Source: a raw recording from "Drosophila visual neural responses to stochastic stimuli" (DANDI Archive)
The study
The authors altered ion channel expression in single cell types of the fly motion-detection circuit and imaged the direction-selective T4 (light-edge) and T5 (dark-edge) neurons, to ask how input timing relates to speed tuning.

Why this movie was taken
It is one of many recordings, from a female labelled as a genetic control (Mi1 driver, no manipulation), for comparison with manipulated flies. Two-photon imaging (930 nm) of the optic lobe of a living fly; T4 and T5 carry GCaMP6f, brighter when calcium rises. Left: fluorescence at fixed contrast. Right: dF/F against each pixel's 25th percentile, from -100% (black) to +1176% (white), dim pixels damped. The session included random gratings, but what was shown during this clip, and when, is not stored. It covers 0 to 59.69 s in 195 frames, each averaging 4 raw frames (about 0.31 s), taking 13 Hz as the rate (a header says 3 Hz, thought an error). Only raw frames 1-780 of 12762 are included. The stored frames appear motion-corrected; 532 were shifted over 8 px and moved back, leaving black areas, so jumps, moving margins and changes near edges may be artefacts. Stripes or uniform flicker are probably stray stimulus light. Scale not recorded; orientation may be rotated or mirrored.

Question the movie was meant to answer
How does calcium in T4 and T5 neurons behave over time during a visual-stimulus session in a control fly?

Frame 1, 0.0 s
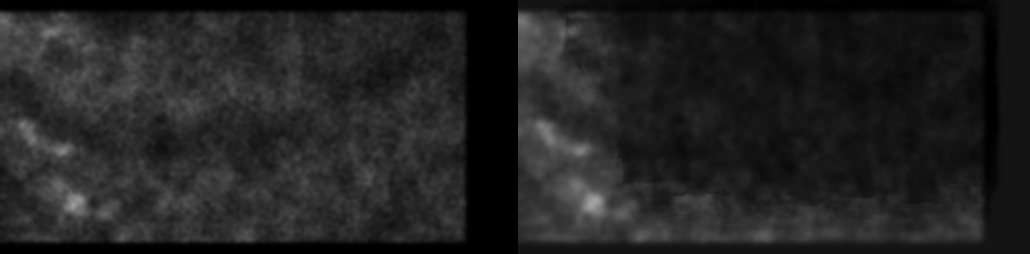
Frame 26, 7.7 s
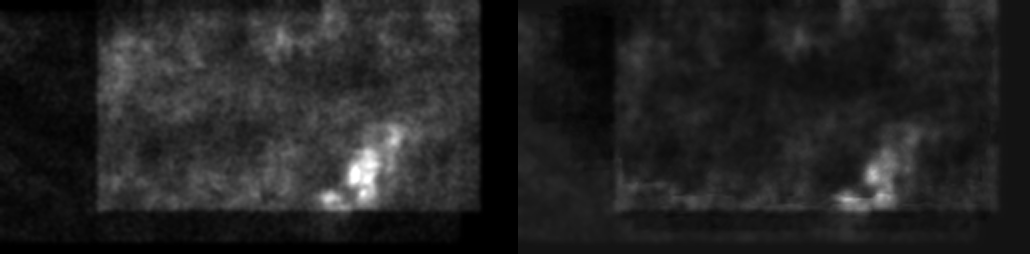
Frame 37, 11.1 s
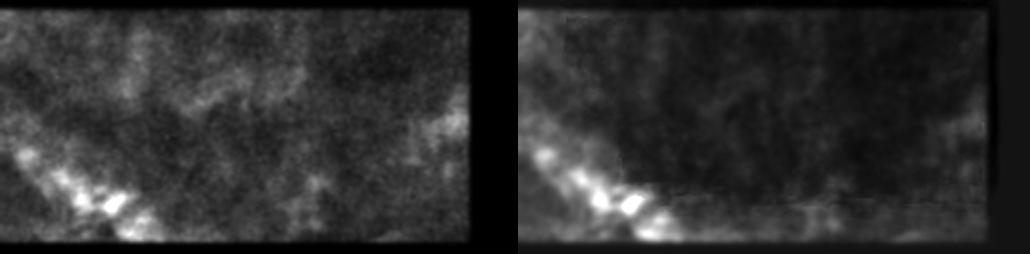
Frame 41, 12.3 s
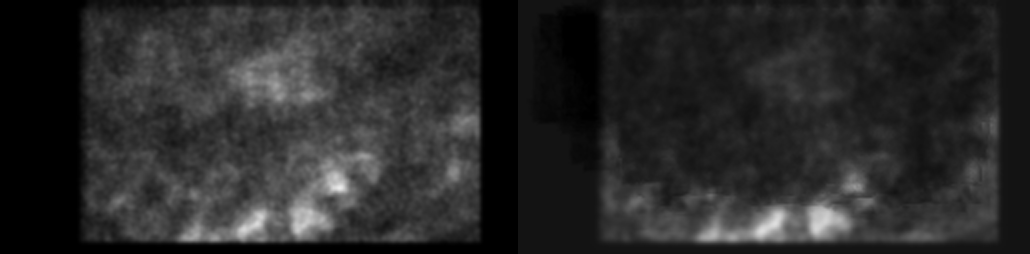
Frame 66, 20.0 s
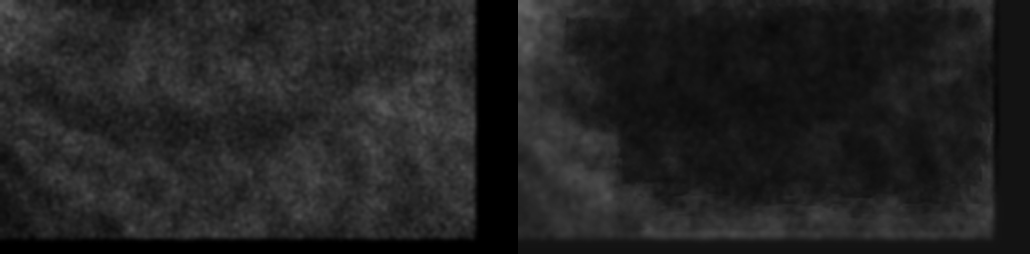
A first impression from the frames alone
The opening sequence seems to recur about 48 s later, suggesting a repeating stimulus. Seen: the near arm of the outer row is bright at 0.0 s and again at 47.7 s. The opposite arm runs outward from 7.4 s and again from about 55.7 s. The near end restarts at 10.8 s and again at about 59.4 s. These lags are all near 48 s. A central group at 4.6 s and another at 52.3 to 53.8 s also match in time, but their positions differ. The branching group at 49 to 51 s has no clear early counterpart, although sampling is poor at 1.5 s. Inference: the stimulus may repeat or share a frozen segment. The two passes would then be repeat trials, giving response reliability without a stimulus log. The notes do not point out this pairing.

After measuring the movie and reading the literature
The opening stimulus probably repeats after 49 seconds
All six flies show the same ordered series of activity waves in the first minute, and the first wave returns about 49 seconds later (clearly in three flies, more weakly in three), so the recordings probably begin with the same repeating visual test pattern.

T4 and T5 neurons report moving light and dark edges, and their processes are laid out as a map of the visual field. An edge crossing the screen should appear as a calcium wave running along the row of processes. The first reader thought the opening waves of this movie returned about 48 s later and guessed a repeating stimulus.

The decisive test, autocorrelation over the whole recording, cannot be run on a 60 s excerpt, and the main movie is weak evidence by itself. Its pattern match at 48 s is not better than chance (r=0.20, 23% of random boxes as good), and its onset lag is 47.6 s. The far arm does brighten at 7-10 s and 56-59 s, with a segment autocorrelation of 0.58 at 48.9 s. The near end restarts in the last two frames. The proposed 0.0/47.7 s pair fails (r at most 0.14).

The other flies carry the claim. In 5 of 5 the first event has its best short-template match at 48.6-49.5 s, and its half-rise returns after 48.5-49.0 s. Three of the five are clear against random boxes and two are marginal. In one of those two the 24 s match is nearly as high. All share one clock from recording start: r 0.69-0.81 in the five, 0.43 in the main fly.

Between the two passes, 6 of 6 flies show four sweeps, two forward at about 12 and 24.5 s and two in reverse at about 34.5 and 46.5 s. All 24 slopes have the expected sign, though six are weak. Sliding windows give unanimous direction only around these four times. The reader missed this: the strongest near-arm repeat in the main movie is 12.3 s later.

Dark pixels stay brighter between the first and second and between the third and fourth sweeps in 5 of 6 movies, not in the main one. I infer light edge, dark edge, then both reversed. Polarity and stimulus identity are untested, and neural signal contaminates these pixels. Frame averaging and registration could not give six flies the same directed waves.

An opening edge sequence is ordinary practice. Another T4/T5 study always started with light and dark edges in four directions, shown at least twice, to select cells (PMC13211874); another separates T4 from T5 by light versus dark edges (PMC10522332). The source paper could not be opened, so its Methods may state this.

Verdict: a shared stimulus whose first step returns near 49 s is well supported; a complete second cycle is not seen. What remains new is timing for files without a log, not biology.

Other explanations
1. Coincidence in a heavily masked movie. For: the main fly's match is not significant and its lag is off by about 1 s. Against: 5 of 5 others have the lag. About 4% for the first-event recurrence; it, or a start-up transient (seen at time 0 in 3 of 5 others), probably explains the failed 0.0/47.7 s pair.
2. Image registration. For: 532 shifted raw frames in the main movie. Against: 203, 438 and 239 list none and 225 only 17, and they show the same lag. Under 2%.
3. A basic 12 or 24.5 s period. For: peaks at about 12 and 24 s in most flies; in 438 the 24 s match almost equals 49 s (0.16 against 0.17). Against: the 12 s partners differ in event content, the 24 s partners run in the opposite direction, and in 203, 313 and 239 the 49 s match is at least twice as high. Partly true: 49 s is about four 12.2 s steps.
4. A frozen segment of the random gratings. Against: isolated slow waves separated by quiet periods. About 8%; no stimulus file to exclude it.
5. Intrinsic rhythm or fly movement. Against: 6 of 6 flies share phase relative to recording start. Under 1%.
6. Stray light alone. Against: travelling waves with signed slopes. Under 2%; it may cause the plateaus.
7. Projection, averaging or excerpting. Averaging 4 raw frames limits timing to about 0.31 s but cannot create directed waves or a 49 s lag. The 25th-percentile dF/F panel was not used; I recomputed from the left panel. The 60 s excerpt could bias the period, since lags over 50.2 s were not testable. My lower-half projection mixes rows and could blur slopes, not order them alike in six flies.

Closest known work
Nearest, PMC13211874 (opened at passages): T4/T5 recordings 'always started by showing ON and OFF edges moving into four directions of motion used for the automated ROI selection', each direction presented at least twice. Same: cells, opening position, edges, repeats. Differs: another study, edges at 20 deg/s in pseudorandom order, no 49 s cycle. What is left as new is only the timing and order in these files.
PMC10522332 (opened at passages): T4- and T5-dominant ROIs identified by responses to light versus dark edges. Same: purpose, two-photon imaging. Differs: no timing in the passages read.
PMC8371135 (opened at passages): a response-quality index from repeated trials, the use proposed in the finding. Differs: known stimulus times.
PMC5582866 (not opened, abstract only): T4 and T5 answer ON and OFF motion in four directions.

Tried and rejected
- Whole-field mean of the main movie: matched the others poorly (r -0.14 to 0.31; 0.14 to their average with a best shift of 12.3 s). Black margins probably contaminate it. Replaced by the 95th-minus-50th percentile measure.
- Frame correlation without removing frame means: dominated by quiet versus active blocks; repeated on spatial patterns, where 438 gave almost equal values at 24.0 s (0.14) and 48.6 s (0.15).
- Near-arm and bottom segments: too few sampled pairs near 48 s; their best lags were 23.7 and 43.7 s.
- Dark-pixel plateau in the main movie: absent; its dark pixels lie at a moving margin.
- The 7.4-10.6 s template ran to the clip's end, so its best lag was cut off at 49.2 s; the shorter template in a check was run for this reason.
- Full-recording autocorrelation: not possible.

